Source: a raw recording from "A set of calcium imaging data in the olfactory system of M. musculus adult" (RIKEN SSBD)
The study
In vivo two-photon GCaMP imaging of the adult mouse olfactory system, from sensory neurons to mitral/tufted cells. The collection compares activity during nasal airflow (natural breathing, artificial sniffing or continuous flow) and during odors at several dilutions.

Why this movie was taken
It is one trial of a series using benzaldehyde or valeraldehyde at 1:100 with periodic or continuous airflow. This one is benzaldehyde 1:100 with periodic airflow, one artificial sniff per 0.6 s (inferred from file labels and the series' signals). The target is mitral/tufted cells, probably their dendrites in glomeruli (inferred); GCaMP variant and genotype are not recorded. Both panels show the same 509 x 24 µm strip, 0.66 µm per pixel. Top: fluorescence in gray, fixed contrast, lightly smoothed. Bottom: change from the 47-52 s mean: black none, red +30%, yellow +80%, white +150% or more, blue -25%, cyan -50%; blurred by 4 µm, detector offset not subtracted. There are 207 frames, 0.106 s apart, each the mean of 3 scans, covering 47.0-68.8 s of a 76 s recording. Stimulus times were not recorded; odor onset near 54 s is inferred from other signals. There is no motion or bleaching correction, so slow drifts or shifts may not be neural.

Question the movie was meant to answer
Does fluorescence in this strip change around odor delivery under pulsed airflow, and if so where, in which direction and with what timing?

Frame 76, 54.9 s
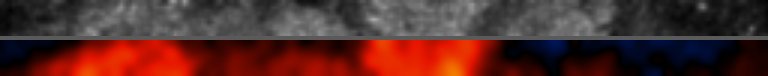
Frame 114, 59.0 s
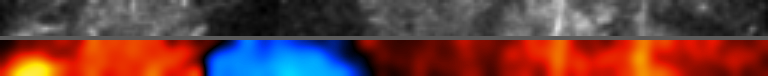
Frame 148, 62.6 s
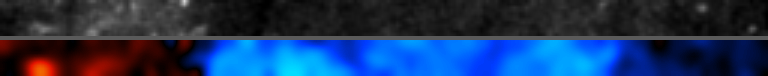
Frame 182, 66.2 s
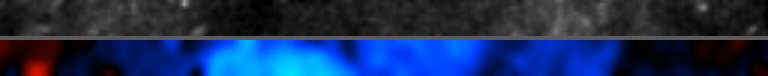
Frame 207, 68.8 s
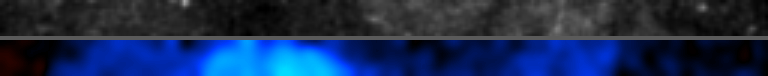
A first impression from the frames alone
One glomerulus keeps pulsing with air for about 5 s after the general stop, far above its pre-odor airflow response. Seen: the outer tufts never exceeded about 13% before odor, dip briefly at the stop, then pulse to about 95%, 77% and 60% while the center and other flank stay 30-35% below their mean. The notes report no such pulses after continuous airflow. Inference: this may be the highest-affinity benzaldehyde glomerulus, reporting traces of odor carried by each air pulse from tubing or mucus. Alternatively, its sensory neurons may remain primed so that airflow alone excites them. Other work indicates that airflow and odor responses share olfactory transduction, so priming is plausible. The first reading is a delivery effect, whereas the second would be a short odor-induced gain in airflow sensitivity.

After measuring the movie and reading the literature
After odor, one bulb patch pulses off-beat
In two of two benzaldehyde trials with pulsed air, one glomerulus-sized patch of mouse olfactory bulb and a small spot beside it kept pulsing for about five seconds after the odor response ended, at a different moment of the air cycle from the ordinary air response; why is untested, and leftover odor is the likeliest cause.

The cause is not tested here: there is no odor trace, airflow trace or dilution series. What is seen is clear.

Before odor, mitral/tufted dendrites in this strip brighten slightly with each artificial sniff. Benzaldehyde then drives most glomeruli strongly, and silences one (B). When the general response ends near 61 s, the center and right flank fall about 30% below baseline. The left patch A and a small spot beside it go on pulsing: 93, 76, 60, 53, 36, 23 and 18% in A, against at most 12% before odor. This holds in 2 of 2 benzaldehyde trials with pulsed air, and in 0 of 2 with continuous air and 0 of 2 with valeraldehyde.

The timing is the surprising part. The pulse due at about 61.0 s does not come, and the next rise is at 61.36 s. Against the pre-odor air clock, 18 of 18 after-pulses in A, and 18 of 18 in the spot, are displaced by more than 150 ms. After valeraldehyde the counts are 0 of 18 and 0 of 18. The shift in A is about 0.22 s early or, equally, 0.37 s late. During odor A stayed within 50 ms. The flank D joins in 15 of 18 pulses.

Could processing have made this? Averaging three scans gives about six samples per cycle, enough for such a shift. Frame loss or a sniff-timing change would move the whole strip. At 64.3-67.3 s the far right is at +81 and +62 ms while A is at -249 ms in both trials. At 61-63 s the far right is too weak and irregular to serve as a clock, so a brief timing change is not fully excluded.

Simple priming should enlarge the pulses at the old phase, and so is unlikely (about 8%). Residual odor remains the best account (about 55%, inferred), but needs the odor to act at a new moment, perhaps building up when flow stops. Against it, the delay does not lengthen as pulses fade, and strongly driven C falls silent at once. A circuit rebound without odor is the main alternative (about 25%). 'Highest affinity' is untested.

The nearest paper I opened, PMC13066794, reports seconds-long post-odor activity in mouse glomeruli, but no displaced sniff-by-sniff pulses in the passages read. The probable source, Iwata et al. 2017, could not be opened. The data are two trials, probably of one field in one animal. An odor sensor and airflow trace, with sniffs withheld after odor, would decide.

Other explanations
1. Primed sensory neurons answering airflow alone (first reader's second idea): about 8% in its simple form. For: needs pulses, and limited to odor-excited structures. Against: higher gain should keep the old phase, but 18 of 18 after-pulses in A leave it, and the air pulse due at 61.0 s gives nothing. Clean-line sniffs would test it; none are available.

2. Altered circuit or sensory state without odor: the old air response is suppressed and a flow-off or post-inhibitory rebound replaces it. About 25%. For: B, C and D are deeply suppressed, B for about 7 s even under continuous air; D returns at the shifted phase (15 of 18 pulses). Against: A swings up to about 4 times its pre-odor range, unlike C and D; nothing similar follows valeraldehyde, although its drive was weaker.

3. Sniff-timing change, valve effect or lost frames at odor end: about 10%. For: A, the spot, D and C are all displaced; and the far right of the strip is also irregular at first (7 of its 18 pulses displaced by more than 150 ms), where it is too weak to time. Against: at 64.3-67.3 s the far right is +81 and +62 ms (column-bootstrap SD 7 and 14 ms) while A is -249 and -249 ms and D -245 and -288 ms. One common time shift cannot give both. Valeraldehyde keeps its timing in 2 of 2 trials.

4. Movement, bleaching, saturation or display: under 2%.

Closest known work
Nearest opened: PMC13066794 (Moss et al. 2026; passages read). Same: two-photon imaging of mitral/tufted dendrites in mouse glomeruli, activity lasting seconds after odor. Differs: its post-odor pattern is inverted relative to the odor response, as C and D show here, whereas A stays excited. The passages read describe no sniff-by-sniff pulses or changed phase. Left as new, within what I read: the after-pulses' displaced timing in A and the spot, 2 of 2 trials.

PMC7378796 (passages read): same, airflow-locked baseline and odor-evoked phase shifts in putative mitral cells; differs, no after-odor shift in those passages.
PMC3027679 (passages read): same, artificial nasal flow in the rat, airflow-patterned mitral/tufted activity, flow-dependent sorption; differs, no after-odor pulses in those passages.
PMC6397952 (passages read): same, bulb responses to falling concentration; differs, spike counts per sniff in awake mice.
PMC3610170 (passages read): same, glomerular mitral/tufted imaging with offset responses ascribed to sniff bursts; differs, sniffs are imposed here.
PMC4208450 (passages read): retronasal odor input; no washout phase in those passages.

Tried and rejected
Ordinary air response at higher gain: rejected by phase. One global timing change or lost frames: disfavoured by the far right at 64.3-67.3 s, but not testable at 61-63 s, where that region is too weak. Repeated frames, saturation, motion: checked. Affinity from first-response timing: A and C rise within the same 0.1 s frame, too coarse to rank. Phase of C: pre-odor air response too weak (SD 23-59 ms). Sign of the shift: early and late cannot be told apart from steady pulses. Steepest-rise timing has outliers even in controls (valeraldehyde A during odor: 214 and 157 ms; D pre-odor maximum 225 ms in 102), so counts are given only with the post-odor controls at 0 of 18. Last search refused.

